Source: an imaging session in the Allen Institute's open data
# More glutamate, less firing: a visual cortex neuron that goes quiet when the mouse runs

A cortical neuron might be expected to fire most when it receives the most excitation. Between rest and running, this one appears to do the opposite. When the mouse runs, glutamate rises at nearly nine in ten of the input sites seen on its dendrites, and the total rises by more than any of the gratings achieves in the resting animal. Yet its rate of detectable firing drops roughly eightfold. It fires mostly while the mouse sits still, on swells of input smaller than the level it ignores for most of a run.

The session shows both sides of one cell, several hundred of its inputs and its output. The inputs identify the grating on the screen almost perfectly. The output is rare, favours one orientation and comes mostly at rest.

## The cell and the experiment

The neuron lies in the primary visual cortex of a 20-week-old male mouse, with its cell body at a recorded depth of about 87 µm. It is presumably a pyramidal cell at the top of layer 2/3. Such cells collect thousands of excitatory synapses from layer 4, from their neighbours and from more distant areas.

The cell carried two fluorescent indicators. A green one on its surface, iGluSnFR4s, reports glutamate released onto it, and may also catch some from nearby synapses on other cells. In other work this indicator detected single vesicles with high spatial precision (Nature Methods 2025, PMC12904790). A red one, RCaMP3, reports the calcium that enters when the cell fires. The calcium events counted here are probably bursts, and single spikes may go unseen.

A two-beam microscope followed the cell body and about 0.6 mm of dendrite, giving 50 samples a second for 19 minutes. The dendrites held 616 usable input sites, 21 to 122 µm from the cell body in a straight line. A site is a spot of glutamate release, and not necessarily exactly one synapse. Three stretches of dendrite were seen by both beams. They count once, and the 26 sites matched between beams provide an independent check.

The head-fixed mouse had no task and was free to run on a disc, which it did 30% of the time. It was fully still for 59%. It watched full-contrast gratings drift in eight directions at two cycles a second. Each grating lasted two seconds, with a second of grey between, and each direction and a blank were shown 40 times.

Percent changes in glutamate below are changes in indicator brightness, given for single sites against their own baselines. "Summed glutamate" weights all sites equally and is measured against a still mouse facing a grey screen. It describes what arrives at the dendrites, and not how much current each synapse passes.

## Running is the largest influence on the summed input

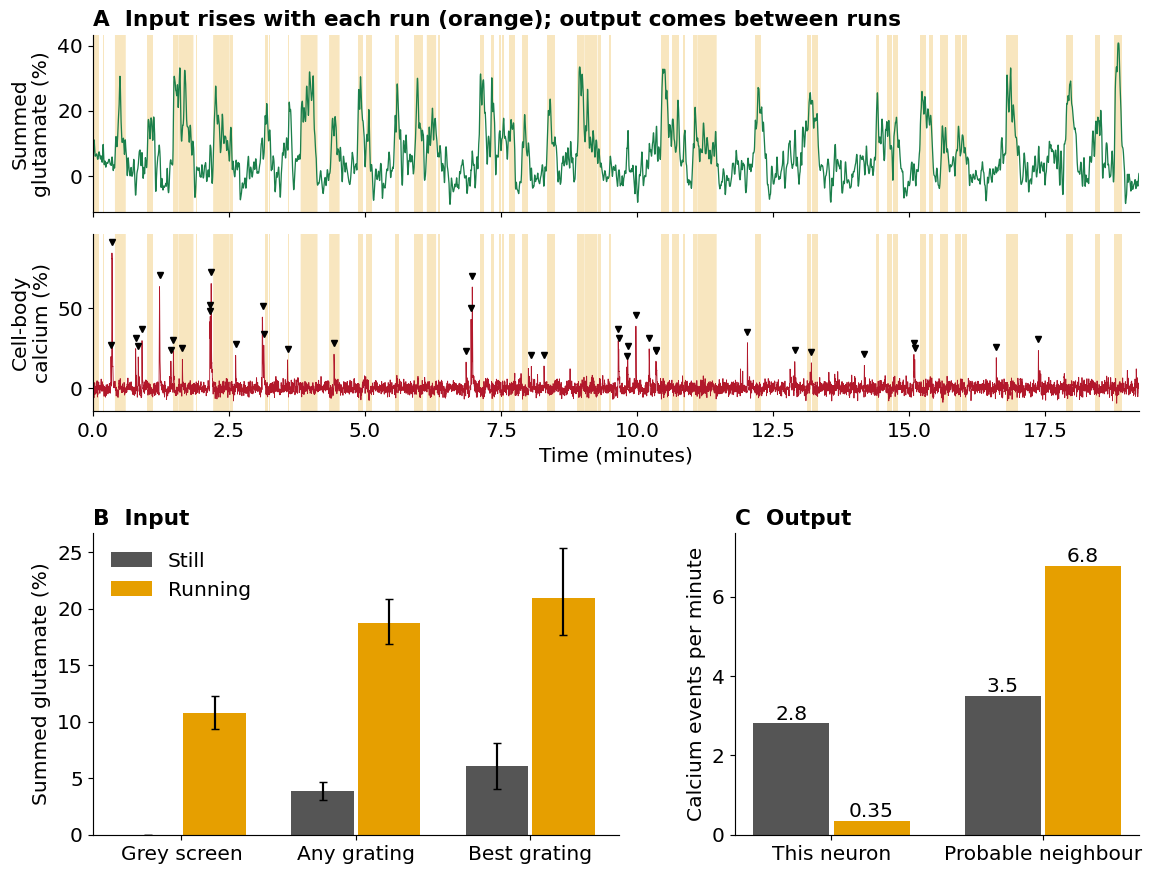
In the still mouse, gratings raised summed glutamate by 3.8% on average, and the best grating raised it by 6.1%. Running in front of a grey screen raised it by 10.7%. Running and gratings together gave 18.7%, more than the two effects added (panel B, with 95% intervals). Of the 616 sites, 538 (87%) rose reliably with running and only 13 fell. Running dominates the sum because it lifts most sites at once. At about six in ten tuned sites, the site's own best grating had the larger effect.

Vision survived this rise. At tuned sites, the gap between responses to the preferred and the perpendicular grating grew about 1.3-fold during running. Responses to the perpendicular grating also grew, from almost nothing to 4%.

Glutamate began to climb about 0.4 seconds before the disc moved, though only a fifth of the rise came that early. It took two to three seconds to settle after the disc stopped. That timing argues against shaking of the tissue as the cause. So does the colour of the change: the raw green signal rose by 11–13% and the red by only 3%. Sites seen by both beams also agreed on how strongly running affected them (correlation 0.84). Some of the rise may be glutamate spilling from synapses on other cells, but large, brief flashes at single sites also became nearly twice as frequent.

Other work shows that excitatory neurons in this area respond more strongly, on average, during locomotion (Pakan and colleagues, eLife 2016, PMC5030095). The dendrites probably sample that rise across hundreds of presynaptic cells. The early start and slow end suggest arousal or a motor-related signal. Running and arousal cannot be separated here, because no pupil measurement was available.

## The cell body fires less during running

The cell body produced 38 calcium events. Thirty-two came while the mouse was still, two while it ran, and four in between. The rates were 2.8 a minute at rest and 0.35 a minute during running. About 11 events should have fallen within runs if firing were unrelated to them (p < 0.001, or 0.003 when closely spaced events count as one). With only two events during running, the size of the drop is loosely known, but it is probably at least twofold.

The contrast was sharpest for the cell's preferred orientation. Those gratings drew 18 events in 96 seconds of stillness and none in 50 seconds of running. The deficit appeared in both halves of the session. Noise at the cell body was only slightly higher during running, and its average calcium did not rise, as it should have if bursts had given way to steady firing.

A chance observation suggests that the silence was not shared by all nearby cells. Two bright red spots, 24 µm apart in depth, flashed together 92 times, and only four flashes coincided with an event in the cell body. They are most likely a dendrite of another neuron crossing the field, and they are not counted among the inputs. This probable neighbour preferred the same orientation, yet its event rate nearly doubled during running, from 3.5 to 6.8 a minute (panel C).

The simplest explanation is that inhibition onto the recorded cell grows even more than its excitation does. Pakan and colleagues found that all three major classes of inhibitory neuron become more active when mice run during visual stimulation. Inhibition was not measured here, so this remains a guess. A neuromodulator that weakens the cell's synapses or suppresses bursting could produce the same picture.

## A modest swell of input precedes firing

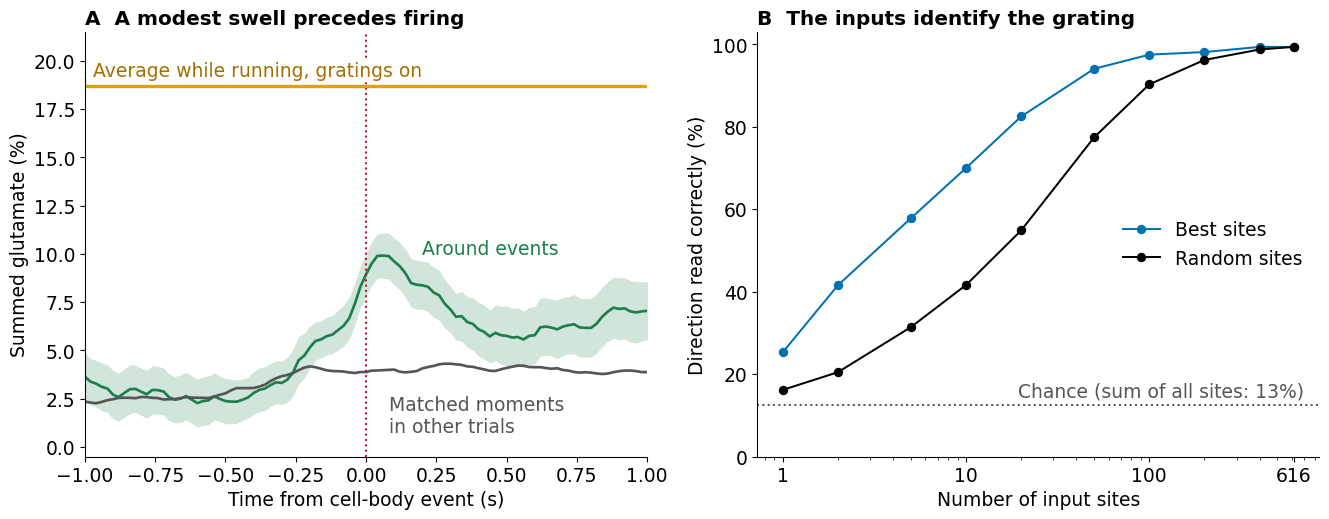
Summed glutamate rose from about 3% to 6% in the 300 milliseconds before a cell-body event, with 74% of sites rising on average (panel A). Much of the early climb also occurred at matching moments of other trials with the same stimulus and behaviour. The excess was reliable only in the last tenth of a second, when the rise was two to three times the matched one (32 well-separated events, p about 0.01). The signal peaked at 10% just after the calcium appeared, though some of that peak is probably red light leaking into the green.

Within the resting state, then, a brief rise in input does go with firing. But the level typical of the moment before an event was exceeded for 89% of the time the mouse spent running. No fixed threshold on summed glutamate can describe this neuron.

Two alternatives to inhibition fare poorly. Running might have made the input smoother, removing the peaks that trigger spikes, but its rapid fluctuations were no smaller during running. Or running might have boosted only irrelevant inputs, but the sites that share the cell's orientation rose too, from 21% to 40% above their baseline during the preferred gratings. A drop at a few unusually powerful synapses, or on dendrites that were not imaged, remains possible.

## A mild bias in the input becomes a sharper preference in the output

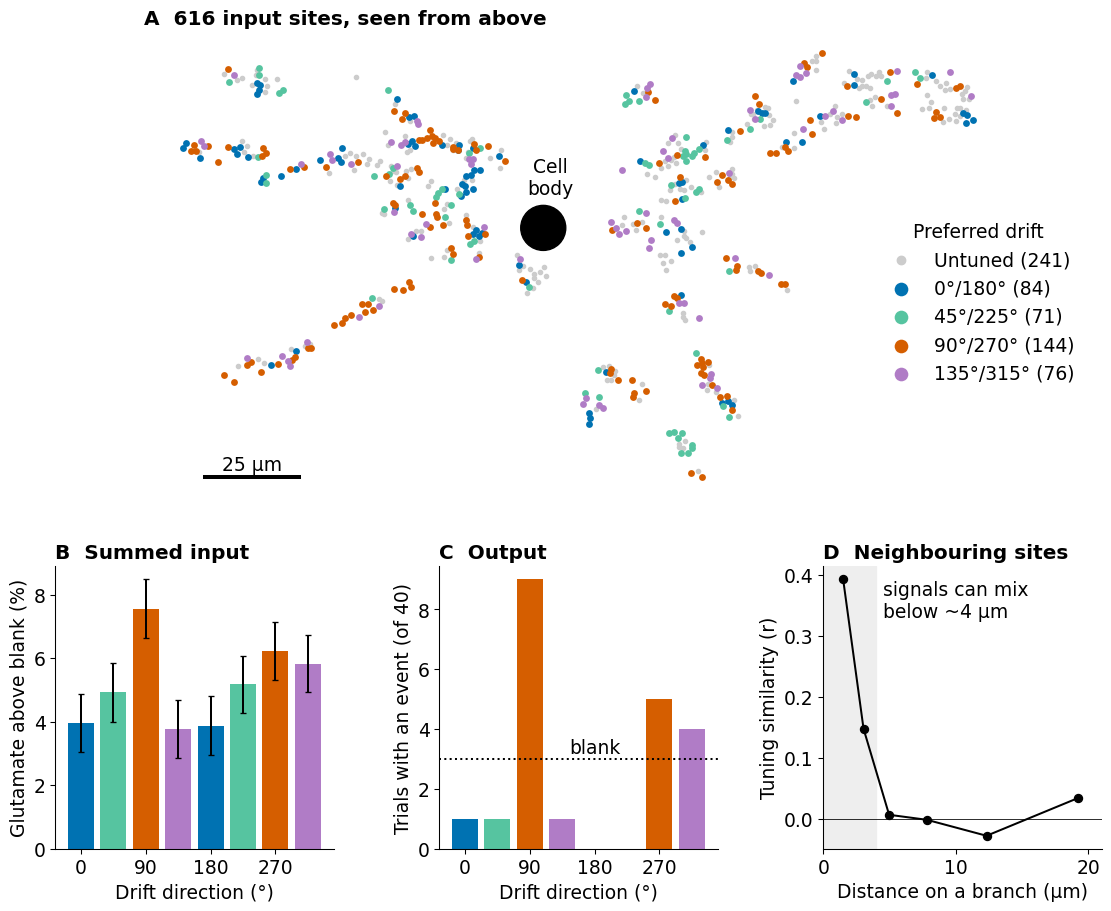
On a conservative count, 375 of the 616 sites (61%) distinguished among the drift directions, where shuffled trials gave at most two. Judged on trials not used to choose its preference, the average tuned site brightened by 16% for its best direction, 10% for the opposite direction and 2% for perpendicular ones. The typical input thus cares more about the orientation of the stripes than about which way they move.

Every orientation was well represented, but one led. The grating drifting at 90° or 270° was preferred by 144 tuned sites (38%), against 71 to 84 for each of the other three. Its share was 40% in each half of the session, although the sites fluctuate together so much that this count alone is marginal evidence (p = 0.06). With running accounted for, summed glutamate responded 1.5 times as strongly to this orientation as to the others (p = 0.002; panel B).

The cell body chose the same orientation. It fired on 14 of 80 trials at 90° or 270°, and on 7 of 240 trials with other gratings, a sixfold difference (p < 0.001; panel C). Its best direction, 90°, was also the best direction of the summed input. Even so, it answered only 9 of the 40 presentations of that grating, and it fired on 3 of 40 blanks. About half of all its events came outside the preferred gratings.

A spike threshold probably does the sharpening, by passing only the top of a broadly tuned input, and seeing only bursts would exaggerate it. The bias need not reflect selective wiring onto this cell. The surrounding population may simply favour that orientation, as the one probable neighbour did.

The inputs showed little sorting by branch. Tuned sites more than 4 µm apart on one stretch of dendrite were not reliably more alike than sites on different stretches, with an average tuning correlation of 0.02 or less in both cases (panel D). One dendrite, at lower left in panel A, favoured the cell's orientation at about two thirds of its tuned sites, but among so many branches that could be chance. Sites within 2 µm were alike (0.39), but at that range light and glutamate from one synapse can spread to the next. Very small clusters are therefore neither shown nor excluded. This intermixing fits other work in which layer 2/3 cells kept their orientation preference after losing their apical tuft or a basal dendrite (Nature Communications 2019, PMC6879601).

## Most inputs follow individual stripes, and a few stand out

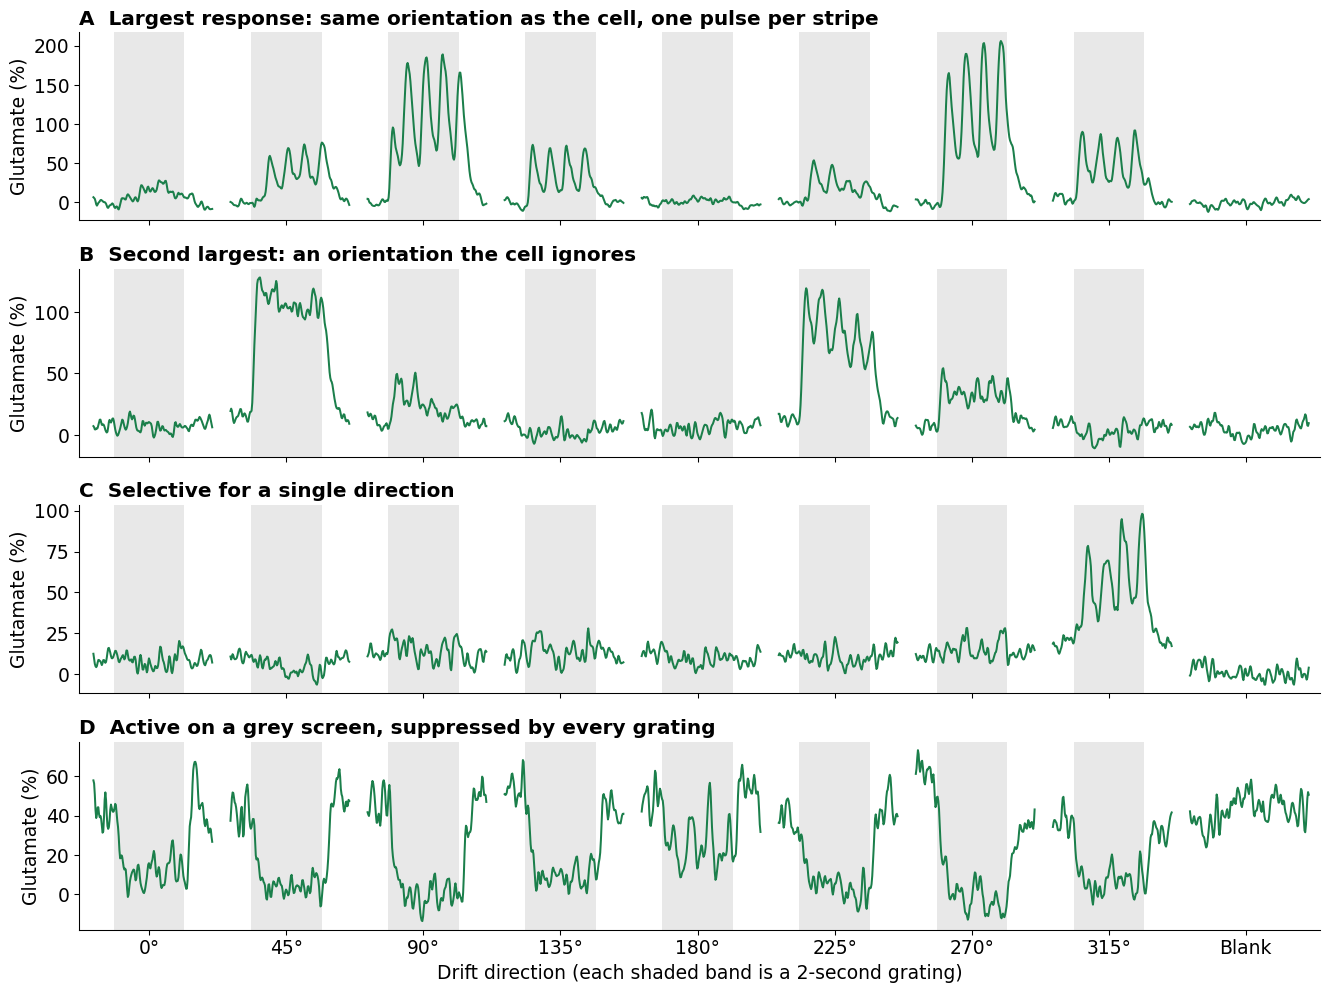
At 454 sites (74%), glutamate pulsed in time with the passing stripes for at least one direction, usually as a ripple on a steadier rise. None did so at an unrelated control frequency. Such pulsing points to presynaptic neurons that care where the light and dark bars fall, as cortical simple cells and thalamic cells do. Different sites pulsed at different moments in the cycle, so their rhythms largely cancelled. For the two preferred directions, only 27% and 37% of the pulse amplitude survived averaging across the rhythmic sites.

The cell body may follow what is left. Of its 14 events during the 90° grating, 11 began within the same 70 milliseconds of the 500-millisecond cycle. These came from only nine trials and include responses to grating onset, so the evidence is only suggestive.

The largest visual response belonged to a site 26 µm from the cell body (panel A). It shared the cell's orientation and pulsed once per stripe. It brightened by about 110% on average, eight times the median tuned site, and responded on 74 of 80 preferred trials. Unlike most inputs it gained nothing from running. It stood 124% above its baseline during those gratings at rest and 104% during runs, a difference within its trial-to-trial scatter. It is no simple trigger for the cell either. In the still mouse its response was about the same whether or not the cell fired.

The second largest response, 30 µm from the cell body, was almost as big (94%) and was tuned to the 45° and 225° gratings (panel B). The cell fired on only one of 80 trials with those gratings. A large, well-tuned glutamate signal close to the cell body is evidently not enough to drive detectable output. Another site answered essentially one direction only (panel C).

Some inputs signalled the absence of a pattern. Averaged over all directions, gratings reliably raised glutamate at 223 sites (36%) and lowered it at 51 (8%), the latter scattered over 19 of the 34 imaged stretches. The most striking released glutamate steadily on a grey screen and fell from 46% to 7% above its baseline during gratings (panel D). It was halfway down in about a tenth of a second and recovered within about a quarter of a second of the grating's end.

Neurons suppressed by contrast are known in the mouse retina, thalamus and cortex, and this axon probably belongs to one. Its origin is unknown. Its presence means that a grating withdraws some excitation from the cell while adding other excitation.

## The pattern of input identifies the grating, but its sum does not

The pattern across all sites identified which of the eight directions had been shown on 99% of held-out trials, against a chance level of 12.5%. Accuracy was about the same whether the mouse was running or still. Ten randomly chosen sites gave 42%, fifty gave 77% and a hundred gave 90%. The twenty most informative sites gave 83% (panel B of the second figure). Image motion and running speed alone gave 21%, so movement cannot account for the result.

Behaviour was also easy to read. A single random site told running from stillness with 70% accuracy, and ten sites reached 88%, where chance is 50%.

Adding the sites together destroyed nearly all the information about direction. Their sum identified it on 13% of trials, because the mild orientation bias was buried under trial-to-trial swings shared across the tree. Stimulus identity lies in which synapses are active, while their total mostly reflects the animal's state. A neuron that simply summed these inputs would be a better detector of running than of orientation. Inhibition that tracks the shared component would remove that problem, and this cell may be a case where it overshoots.

## The inputs adapt a little over seconds and hardly at all over minutes

Summed glutamate peaked about half a second into a grating and sagged by 30% by the end. The sag barely touched the selective part of the response. At tuned sites, the response to the preferred grating slipped from 18.6% to 17.2%, and the response to the perpendicular grating from 4.8% to 3.3%. The two losses were nearly equal in size, so tuning became relatively sharper.

Depletion of vesicles should have cost the most active synapses the most. An equal loss suggests instead a brief, untuned surge at stimulus onset that fades. Part of that surge may be behavioural, since the mouse tended to speed up just after a grating appeared, but the sag also occurred when it was still.

Across the session the inputs were stable. In the still mouse, the gap between preferred and perpendicular responses was 12.8, 12.7, 11.9 and 13.2 percentage points in successive quarters. Tuning curves matched as well between the first and second halves (median correlation 0.73) as between interleaved trials (0.74).

The output did decline, with 15, 9, 8 and 4 events in the same quarters (two more came before the gratings began). The cell may have grown less excitable under steady input. However, its red fluorescence faded by 26% over that time, and a fading indicator could also hide events.

## What this cell shows

This is one neuron in one mouse, with 38 output events and a sample of inputs that leaves out most of its synapses, including the far reaches of its dendrites. It cannot say how common such cells are. It does show that the glutamate arriving on a neuron can match its preferred orientation while pointing the wrong way about the state in which it will fire. The imaged dendrites received a strong running-related boost along with an accurate description of every grating. Unless the unseen inputs behave differently, the cell's silence during running probably arises after glutamate is released, in inhibition, in synaptic weights or in its own excitability.

